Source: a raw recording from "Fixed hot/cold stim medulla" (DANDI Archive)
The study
The authors image live larval zebrafish by two-photon microscopy while the water flowing past them is warmed and cooled, to ask how neurons of the medulla represent hot and cold. Optical planes were recorded one after another, each during its own run of about the same 18 min temperature sequence.

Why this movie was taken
It is one recording of many, not chosen for what it shows and possibly uneventful. Fish 76, 5 days post fertilisation, nac -/-; Elavl3-H2B:GCaMP6s; plane index 4, aimed at the medulla; neighbouring regions may be in view. Each small spot is a neuronal nucleus, brighter when its neuron is active. One grey panel, 171 frames, 0-1068 s, each a 6.3 s average (15 raw frames), so faster events are blurred; 0.893 µm per pixel. Approximate temperatures: 24.8 °C at 0 s; 19.2 at 78 s; 24.8 at 104 s; 30.1 at 162 s; 28.7 at 196 s; 33.4 at 225 s; 31.8 at 318 s; 18.9 at 416 s; 24.8 at 544 s; 31.9 at 663-734 s; 25.7 at 809 s; 18.6 at 926 s; 28.1 at 1008 s; 25.4 at 1051 s; 29.4 at 1068 s. Fixed contrast, light smoothing; motion and bleaching uncorrected; focus may drift; fine speckle is photon noise; orientation may be rotated or mirrored.

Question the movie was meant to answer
Does the fluorescence of nuclei in this plane change with water temperature, and if so where and when?

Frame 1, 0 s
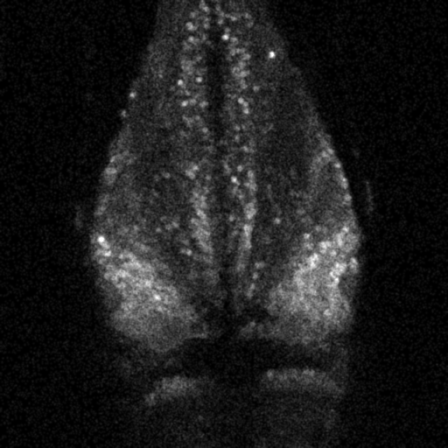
The hindbrain of a 5-day-old zebrafish is sitting near its starting temperature of 24.8 °C, before the first cooling. The medulla probably tapers toward the spinal cord at the narrow end, where paired columns of neuronal nuclei flank a dark midline. The dense, brighter lateral masses at the broad end are probably cerebellar granule cell territory, and the faint bands beyond the dark gap probably belong to the caudal tectum. The darker lateral medulla is likely mostly neuropil, where axons and dendrites lack the nuclear label.

In larval zebrafish, trigeminal and other somatosensory neurons detect skin temperature and carry it into the hindbrain, where other work finds cells that track warming, cooling or absolute temperature and circuits that shape swimming. H2B:GCaMP6s reports calcium that reaches the nucleus after a neuron fires, so its signal rises and falls over seconds. That is slow, but adequate for temperature ramps lasting tens of seconds.

A few isolated nuclei stand out in the medial columns and at the lateral margins, roughly on both sides. They may be spontaneously active, or simply contain more indicator or lie better in focus. One frame cannot separate these; the test is whether the same nuclei change reproducibly across the repeated cold and warm phases.

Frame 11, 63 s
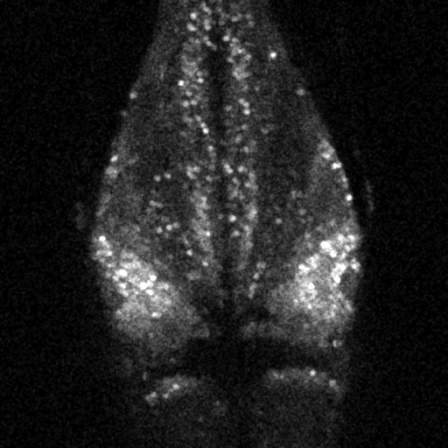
During the first cooling, neurons on both sides of the hindbrain become more active, most strongly in the probable cerebellar granule cell territories. H2B:GCaMP6s changes little over the first 20 s. By 44 s a loose group of nuclei lateral to one medial column has brightened, with a weaker counterpart across the midline. The granule cell masses then keep gaining bright nuclei through 63 s, as do the medullary margins and, sparsely, the tectal bands.

Cold-sensitive somatosensory input probably recruits medullary neurons, and the cerebellum may receive that signal or a copy of a swim command. The later cerebellar peak could also reflect slow accumulation of nuclear calcium. Arousal or movement remains possible, and a small focus shift could sharpen some nuclei. Cooler GCaMP may fluoresce slightly more, but neighbouring nuclei change unequally, and one bright paramedian nucleus has dimmed, suggesting spontaneous activity there. Rewarming will test whether this activation follows cold.

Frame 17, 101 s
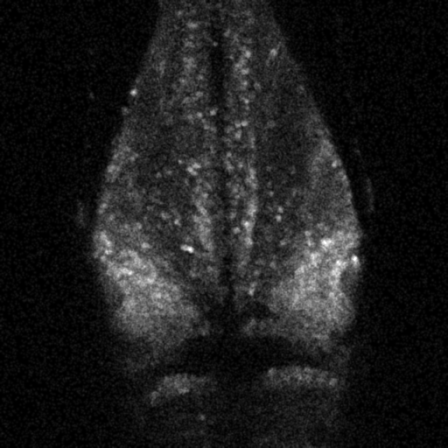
Activation of the hindbrain population peaks around the coldest water and then collapses as the bath rewarms, as expected if the drive is cold or cooling. The probable granule cell territories stay densely active on both sides to about 82 s, start losing bright nuclei at 88 s, and by 101 s, near 24.8 °C, have mostly returned to a diffuse glow. Medullary nuclei fade too. The decay takes 10-20 s, so slow calcium clearance from nuclei probably adds to any lag in firing.

Individual neurons differ. A small paramedian cluster brightens through 69-88 s, outlasting the granule cell peak, then fades. On the opposite side, two adjacent nuclei light up only at 94 s and stay bright, making them candidates for warming-sensitive or cold-offset neurons, or simply spontaneous activity.

Some fading could be focal drift with temperature, since many column nuclei blur or are replaced by others. Only repeated cycles can separate these.

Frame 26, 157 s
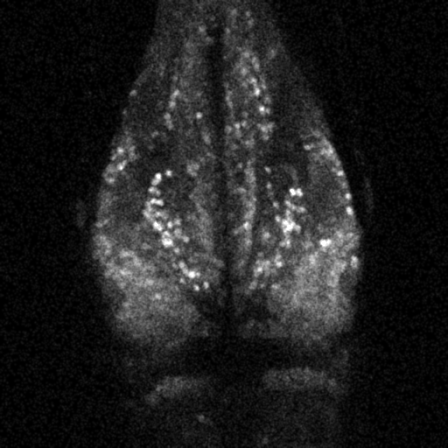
Warming recruits a largely new medullary population, nearly mirror-symmetric across the midline and distinct from the granule cell territories that dominated the cold response. A few nuclei lateral to the medial columns are active by 138 s, remain modest at 151 s, then join many neighbours in two bright arcs by 157 s, at 29-30 °C. Some positions in these groups were also bright, more weakly, late in the first cooling, so a minority of the cells may answer to change in either direction. The granule cell masses stay mostly diffuse.

The late jump, against a gradual ramp, suggests heat input crossing a threshold, perhaps amplified by recurrent circuits, or a swim or arousal event triggered by heat. Strings of nuclei farther caudally and at the lateral margins appear in the same single frame while the medial columns blur, so a brief movement probably exposed other cells there. The arcs themselves were already forming at 138-151 s, which makes new firing the better reading for them.

Scattered caudal nuclei were active mainly at 113-138 s, then mostly faded. The pair that lit at 94 s was dark by 113 s, so sustained warmth coding is unlikely there; cold offset or spontaneous activity remains possible.

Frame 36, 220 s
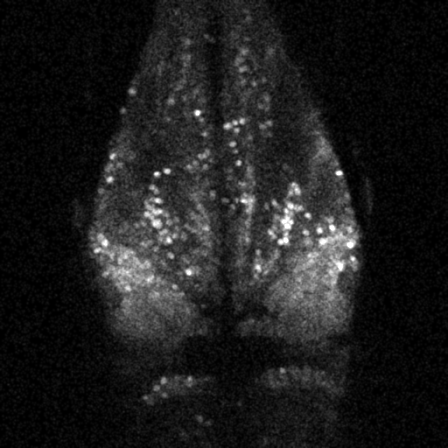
The second, stronger warming recruits more hindbrain neurons on top of a sustained medullary response. The paired groups lateral to the medial columns stay active throughout, weaken by roughly a fifth at 201-207 s, just after the water bottoms out near 28.7 °C, and are strong again by 214-220 s, near 33 °C. That persistence fits neurons encoding warmth level, perhaps with recurrent support, though slow nuclear calcium would smooth and delay any dip.

Other neurons join mainly from 207 s: a short paramedian row, more nuclei across the midline, and many at the medullary border of the probable granule cell territories, denser on one side. A few tectal nuclei light up by 220 s. These cells may have higher heat thresholds, or reflect arousal or swimming at noxious temperatures. Part of the row was already active at 170-176 s and dimmed at 188 s, which supports temperature dependence.

The caudal strings and parts of the arcs seen at 157 s were gone or rearranged by 170 s, so that jump did include a brief movement, but the lateral groups themselves outlasted it.

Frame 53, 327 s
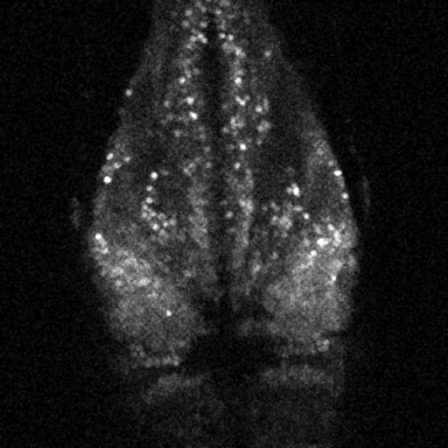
Medullary neurons hold their heat response through about 90 s of warm water, with only modest fading, as expected if they encode warmth level more than warming itself. The paired lateral groups, the short paramedian row and the nuclei bordering one granule cell territory remain recognisable from 220 to 308 s while the bath eases from about 33 to 32 °C. Recurrent excitation or tonic heat input could sustain them. The tectal nuclei instead faded by 239 s, suggesting a transient response or spontaneous activity, whereas one isolated nucleus within the other granule cell territory stays bright from 239 s.

At 327 s, just as cooling begins, nuclei appear throughout the caudal medial columns, the paramedian row gives way to a different cluster, and the lateral groups weaken. A cooling-onset response is possible, but a band of nuclei also emerges beside the cerebellar-tectal gap, as it did briefly at 258 s in steady heat. Movement or tilt bringing other cells into focus therefore probably explains much of this change.

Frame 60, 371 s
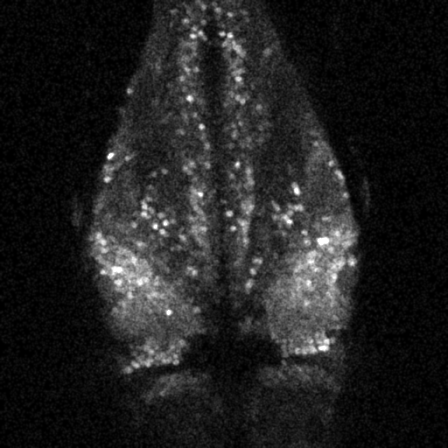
As the water cools through about 25 °C, the heat-active medullary population partly switches off and cold-phase activity begins to return in the cerebellum. Neurons at the outer caudal edge of one lateral group fade, and several in the caudal medial columns dim. Lateral-group neurons nearer the midline brighten again at 364 s, so these groups probably mix warmth-coding cells with others sensitive to falling temperature.

The probable granule cell territories gain bright nuclei from 358 s, well before the cold minimum. That repeats the first cooling and favours a response to cooling or to a drop from the warm state. A paramedian row on one side and a pair beside the midline also brighten at 358-371 s.

The band beside the cerebellar-tectal gap strengthens on both sides and widens into several rows of nuclei, so slow axial drift probably contributes alongside any activity. The isolated granule-territory nucleus stays bright through cooling, so it is unlikely to encode warmth.

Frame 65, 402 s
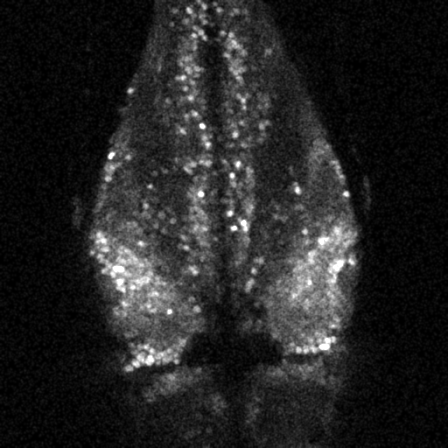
Deepening cold shifts activity away from the paired lateral medullary groups and toward the medial medulla and the probable granule cell territories. Lateral-group neurons on both sides dim by 377 s, are mostly faint by 383 s and stay so as the water reaches about 21 °C. Their rebound at 364-371 s was therefore brief, probably an adapting response to cooling or a movement-linked burst. Sustained cold coding is unlikely, while loss of heat drive or cold-driven inhibition could explain the low state. One elongated nucleus beside the group stays bright, so the silencing is selective.

Near the midline, a third nucleus brightens beside the existing pair at 383-390 s and the trio remains active. These are the positions of the paramedian cluster that lit at 69-94 s in the first cold and was dark through the heat, so the cells are strong candidates for cold coding. The nearby row of three nuclei persists with little change. More granule-territory nuclei brighten gradually, repeating the first cooling, and the caudal columns rise to a second, higher level from about 390 s.

Nuclei along the cerebellar edge and in the medial tectum brighten too. Edge nuclei also appeared near 69-88 s, so cold-driven activity probably adds to any continuing focal drift there.

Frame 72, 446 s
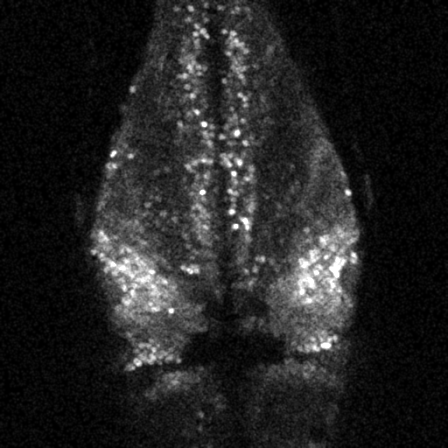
The probable granule cell territories reach their strongest activity only after the water has settled at about 18.5 °C, so they are not simply following the rate of cooling. One territory levels off by about 420 s, as cooling ends; the other climbs further at 440-446 s, some 25 s into steady cold, when many discrete nuclei emerge from its diffuse glow. Sustained cold, slow integration or nuclear calcium build-up could explain the late gain. A swim-related burst remains possible.

Near the midline the trio stays bright as the temperature stops changing, which fits tonic cold coding. A short row bordering the medial column across the midline brightens from 408-415 s and persists. The opposite row loses its most rostral member after about 427 s. The elongated nucleus spared earlier also fades by about 440 s, although the cold continues, so it tracks cooling or adapts and does not encode the cold level. The lateral groups remain faint. The dimmer band at the cerebellar edge and regrouped column nuclei suggest some continuing focal drift or adaptation.

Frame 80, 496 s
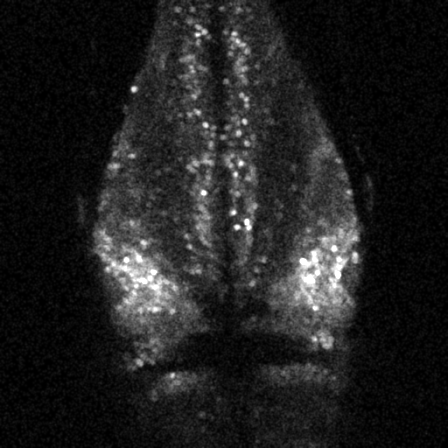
The probable granule cell territories stay active on both sides throughout the 18.5 °C plateau, so falling temperature is not needed to sustain them. Discrete nuclei remain dense at 496 s, about 80 s after cooling ended, and the overall signal barely declines. Nuclear calcium cleared within 10-20 s during the first rewarming, so continued firing is more likely than slow decay. Tonic cold input or a persistent arousal state could drive it.

The paired lateral medullary groups remain faint and the midline trio stays bright with almost no adaptation, as expected for cells reporting opposite ends of the temperature range.

Beside the rostral end of one medial column, two neighbouring nuclei brighten at 465 s, peak around 471-477 s and fade by 490 s. The brighter one occupies the site of a nucleus from the pair that lit at 94 s. Here the temperature is constant and its former partner is only weakly active, so this cell can fire without rewarming. The nearby paramedian row fades gradually, and the long-bright granule-territory nucleus dims from about 465 s. Nuclei along the cerebellar edge also dim as the dark gap widens, so focal drift or adaptation may contribute to these losses.

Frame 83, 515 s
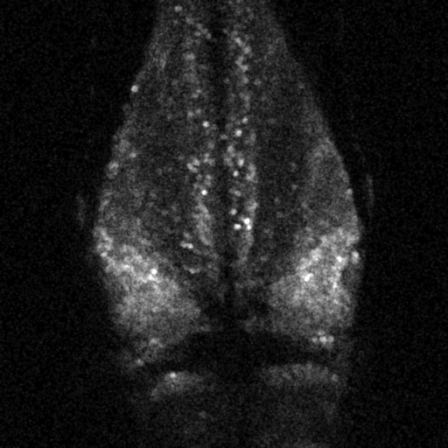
The cold-phase activity of the probable granule cell territories switches off on both sides within about 20 s of the start of rewarming, while the water is still cold. Warming begins near 497 s; many discrete nuclei remain bright at 503 s, fewer at 509 s, and by 515 s, at about 21 °C, mostly a diffuse glow with a few bright nuclei is left. During cooling the same territories were well lit at this temperature, and nuclear calcium lags firing, so the neurons probably stopped even colder. A fixed cold threshold therefore does not fit. Warming itself may suppress these cells, perhaps because cold receptors fall silent when skin warms, or a network or arousal state may have ended.

The midline trio dims only slightly, so it does not follow the granule cells, while a nucleus just caudal to it fades more. Two adjacent nuclei beside the opposite medial column brighten at 515 s, at the positions of the pair seen at 94 s, again just after rewarming began. The lateral medullary groups stay faint.

Many caudal column nuclei also fade, and the cerebellar edge changes, so a focus shift may exaggerate the losses.

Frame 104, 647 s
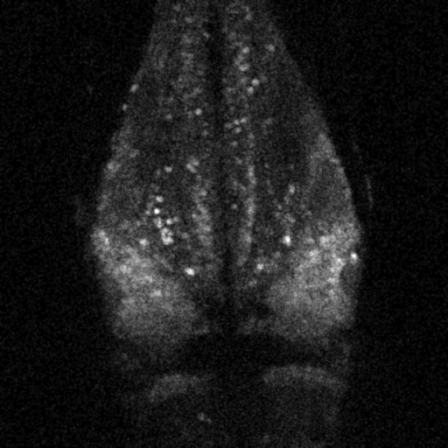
Renewed warming brings back the medullary heat response on both sides. The paired lateral groups are nearly silent through the hold near 25 °C, a few nuclei appear at 641 s, near 28 °C, and the groups are bright at 647 s, near 29 °C. One side is stronger, and a roughly mirror-symmetric pair of nuclei near the rostral ends of the columns joins them. Recurrence at much the same temperature as the first warming, on a ramp of similar speed, supports a threshold on warmth level near 28-29 °C, although blurred caudal columns suggest a small movement may accompany the jump.

The midline trio finally switches off by 540 s, near 24.3 °C and some 15 s after the granule cells, strengthening the case for cold coding, while the granule cell territories stay mostly diffuse.

Before the heat response, small bilateral clusters nearer the midline become active from about 528 s and fade by 603 s, although the water then stays near 25 °C. Their brief activity fits a rewarming or intermediate-temperature response that adapts. A caudal column burst at 553-559 s is gone by 578 s, probably spontaneous or swim-related.

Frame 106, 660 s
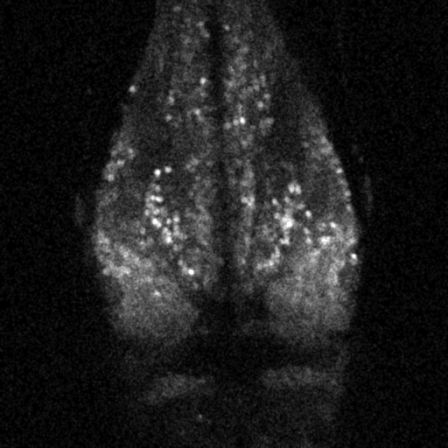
The medullary heat response spreads through both lateral groups as the water warms from about 29 to 31 °C, and the weaker side catches up. By 653 s, neurons fill out an arc on each side, including a bright adjacent pair at the caudal end of the lagging group. By 660 s its centre is strongly active, and curved strings of nuclei extend toward the rostral ends of the columns. Recruitment spread over about 2 °C suggests staggered heat thresholds, perhaps amplified by shared excitation or by a heat-triggered swim or arousal event. About two thirds of the nuclei bright in the first warm phase are bright again, so this is largely the same population. The granule cell territories stay mostly diffuse, though nuclei brighten at the medullary border of one.

Caudal column nuclei and both lateral margins also change abruptly at 653 s, recalling the arcs and strings at 157 s. A similar rearrangement occurred at 245 s in steady heat, so it is better read as a small recurring movement than as a warming response. The medial columns blur, and the lagging group's brightest nucleus at 647 s is lost within one frame, faster than the calcium decay seen earlier.

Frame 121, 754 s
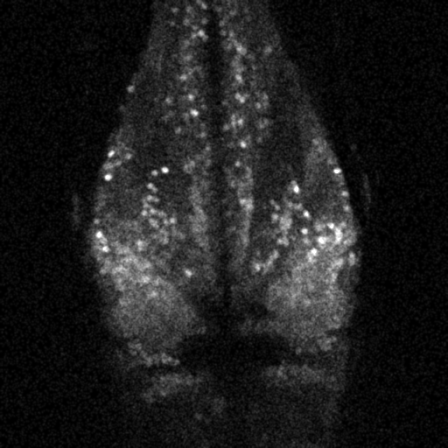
Medullary neurons sustain their heat response through more than a minute near 31.9 °C with only gradual fading, repeating the earlier warm plateau and favouring warmth level over warming rate. Both lateral groups stay recognisable to 754 s, though the densest clusters weaken and one curved rostral string is largely lost by 691 s. Adaptation or bleaching could explain this slow decline. Meanwhile, nuclei bordering one granule cell territory grow brighter from about 704 s, followed by a few at the opposite outer margin by 722 s. Slowly integrated heat input or delayed recruitment could drive them, and they remain bright as the water cools to probably about 30 °C.

Between 741 and 754 s, shortly after cooling begins, the medial row of three nuclei gives way to another cluster, caudal column nuclei sharpen and bands reappear at the cerebellar-tectal gap. This repeats the 327 s change, so it is probably linked to cooling onset rather than chance. Temperature-driven focal shift or evoked movement still explains the newly visible bands better than firing alone.

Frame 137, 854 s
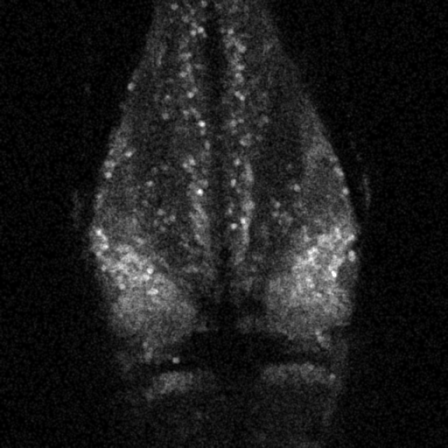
As the water cools from about 30 to 25 °C, the medullary heat population switches off and midline and cerebellar cold-phase cells only begin to return. The lateral groups decline on both sides: one curved rostral string is largely lost by 773 s, the groups fall to half near 29 °C, and most of the rest is faint by 854 s, as expected for warmth-level coding.

Caudal column neurons instead brighten from 773 s, peak around 792-798 s and fade by 836 s, as the water eases from about 25.5 to 25 °C. They did much the same early in the second cooling, so part of this population probably responds to cooling from warmth.

Near the midline, a pair of nuclei appears from 785 s and, after a dip, strengthens with a neighbour through 836-854 s. They occupy the positions of the earlier trio, so a third onset during cooling supports cold coding. Small bilateral clusters farther rostrally are active around 804-823 s, near 25-26 °C, then fade. Most lie where nuclei were active at 364-371 or 578 s, favouring intermediate-temperature tuning.

The probable granule cell territories brighten only slightly from about 823 s, to roughly a quarter of their earlier cold level at 854 s, so 24.7 °C is near the edge of their range. The gap bands largely vanish after 836 s, so focal drift may still contribute.

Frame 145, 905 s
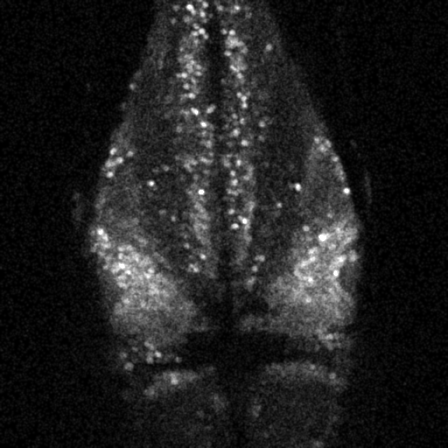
Cooling resumes after a pause near 24.5 °C, and cold now recruits neurons along the medullary columns while granule-territory activity grows on both sides. The granule territories start from a modest level, begin to climb at about 880 s and are well lit by 905 s, near 21 °C. Individual nuclei come and go, including one near the medullary border that peaks around 873-880 s. Their rise only when cooling resumes, after a minute near 24.5 °C with little change, fits cold drive that grows below about 24 °C.

Caudal column nuclei begin to stand out at 886 s, near 22.5 °C, and brighten further by 898-905 s, joined by small clusters near the rostral ends of both columns and cells at both margins. They may be cold-recruited below about 22 °C, or reflect a swim or arousal event. A nearly mirror-symmetric lateral pair also lights up from about 892 s; one member is at the site of the elongated nucleus that outlasted its neighbours in the second cooling. The midline trio persists, while the heat-active lateral groups stay faint.

Nuclei also emerge beside the cerebellar-tectal gap and in the medial tectum, as in both earlier colds. That recurrence fits cold-driven cells, although a temperature-linked focal shift may exaggerate it.

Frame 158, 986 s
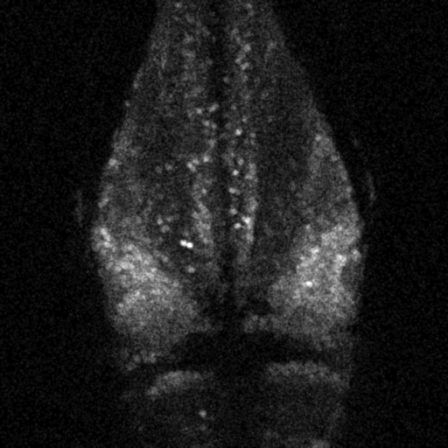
Cold-phase activity persists through the plateau near 18.4 °C, then collapses together across the hindbrain within about 15 s of the start of rewarming, while the water is still only 19-21 °C. The probable granule cell territories keep many discrete nuclei to 961 s, fewer at 974 s, and are mostly diffuse by 986 s. This third switch-off again comes colder than the temperature at which the cells came on, so rewarming itself, more than a fixed threshold, probably ends the activity.

Cold neurons differ in timing. The mirror-symmetric lateral pair is largely lost by 942 s, early in the steady cold, suggesting cooling sensitivity or adaptation. The midline trio stays strong to 980 s and only then dims, as expected for tonic cold coding.

Two adjacent nuclei beside the opposite column light up at 980-986 s, just after rewarming starts, and just caudal to a pair that brightened from 930 s and has now faded. The trio holds its position, so this is probably new firing. They match the positions of the pair seen at 94 and 515-521 s, strengthening a rewarming or cold-offset role.

Caudal columns and the gap bands also fade, so a focus shift may exaggerate the collapse.

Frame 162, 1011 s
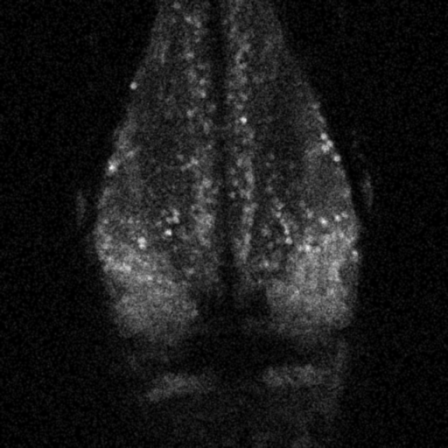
The medulla now switches from cold-phase activity to a rewarming response as the water climbs quickly from about 21 to 28 °C. A few nuclei in one lateral region brighten by 993 s, near 23 °C, and the opposite side follows over 999-1005 s, at 25-27 °C. By 1011 s, near 28 °C, a curved string extends along the lagging side, and nuclei light at the medullary border of its neighbouring granule cell territory and at both outer margins. The granule cell masses stay diffuse, and the midline trio is mostly lost by 993 s.

These early cells are mostly not the main heat population. About two thirds of the nuclei bright at 999 s coincide with the small clusters that were active at 534 s, after the previous cold, and few with those active in strong heat. They therefore probably signal rewarming from cold or intermediate temperature, which leaves the heat group's threshold near 28-29 °C intact; the string at 1011 s may be its first sign.

The pair lit at 986 s dims within one frame and is gone by 999 s, favouring a brief rewarming or cold-offset burst.

The marginal nuclei appear abruptly at 1011 s as column nuclei change and the cerebellar-tectal edges blur, so motion or refocusing may contribute there.

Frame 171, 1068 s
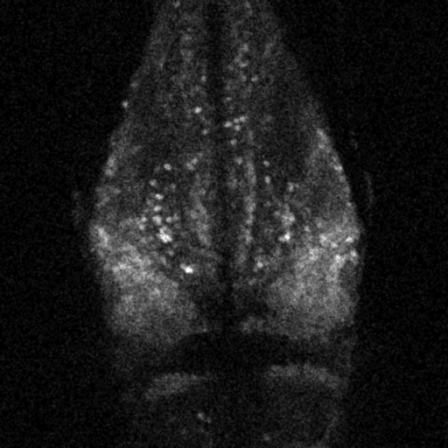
The medullary heat neurons switch on, off and on again within about a minute, following brief warming, cooling and rewarming. Both lateral groups are strongest at 1018 s, near 28.3 °C, weaken by 1030 s and are largely quiet by 1055 s, after the water dips to about 25.4 °C. By 1068 s, at 29.4 °C, both are bright again, with a very bright adjacent pair near the rostral end of one column. This reversal rules out bleaching as the cause of the fade and puts their working range at about 28 °C and above, as in the earlier warmings.

Caudal column neurons instead brighten through 1030-1049 s, more on one side, and fade by 1068 s. This is the third such rise soon after cooling starts from warm water, and this time no band appears beside the cerebellar-tectal gap, so a cooling response is more likely than tilt. The granule cell masses gain only slightly and never regain their dense cold activity, so this mild cooling is insufficient.

At 1068 s a midline row of nuclei appears while the columns blur and the cerebellar edge changes, so a focus shift probably altered which cells are visible, though not the bilateral return itself.

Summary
Temperature signals, probably arriving through somatosensory neurons, engage two largely opposed populations here. In cold, discrete nuclei fill the probable cerebellar granule cell territories on both sides (about 45-93, 370-513 and 870-985 s). Activity holds through steady 18.5 °C water and collapses within 10-20 s once rewarming is under way, at about 21-22 °C. A midline trio is active in all three colds and switches off later, near 23-24 °C. In warmth, paired medullary groups lateral to the columns take over (about 153-327, 647-754 and 1018 s, and again by 1068 s). They reach half strength near 28-29 °C in each warming, hold their activity with slow fading through warm plateaus, and are nearly silent in steady deep cold. Caudal column neurons brighten soon after cooling starts from warm water and again below about 22 °C. Smaller sets respond briefly during rewarming or near 25 °C. Nuclear calcium reports slowly, so onset order does not establish circuit order. Movement contributed to abrupt changes at 157, 245 and 653 s, mainly in the caudal columns and margins.

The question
Yes. Many nuclei change with water temperature, and the movie answers this clearly at the population level but only partly for single cells. At 220 s, in heat, both lateral medullary groups are active while the granule territories are mostly diffuse. At 496 s, in steady cold, this is reversed and the midline trio is bright. The frame at 905 s repeats the cold pattern and 660 s the heat pattern; about two thirds of the heat nuclei recur. Bilateral recurrence and opposite signs argue against bleaching or temperature-dependent indicator brightness. Lateral heat groups recur in another plane of this fish, and bilateral cold clusters recur in that plane and in another fish. Column, marginal and cerebellar-edge changes are less certain, because the tissue shifts sideways by about 4 µm, following temperature with roughly a minute's delay. Without tail recording, swimming or arousal remain possible intermediaries, although free larvae swim less often at 18 than at 26 °C [PMC8456632], so a simple swim-command copy would not be expected to grow in cold.

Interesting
1. The granule territories do not follow a fixed cold threshold. They reach half strength at about 22-25 °C on cooling but lose half at 20.5-22.5 °C on rewarming, and calcium lag should mask such a gap. A second fish behaves similarly. Warming may suppress them, or cold receptors may fall silent as skin warms. Confidence is moderate; slow staircases in both directions, with granule-specific indicator and tail recording, would test this.

2. Heat neurons and rewarming neurons appear separate. The small clusters lit at 993-1005 s, at 23-27 °C, mostly coincide with those at 534 s after the previous cold, not with the main heat nuclei, whose threshold stays near 28-29 °C. Confidence is moderate; ramps of equal speed from different starting temperatures would separate rate, level and history.

3. Cold may have separate level and offset channels near the midline. The trio is tonic, whereas a pair beside the opposite column fires together at the start of each rewarming (94, 515-521, 980-986 s), at the same positions. One member also fired at 465-477 s in steady cold, so it is not purely an offset cell. Confidence is moderate; motion-corrected volumetric tracking over repeated cold steps would test this.

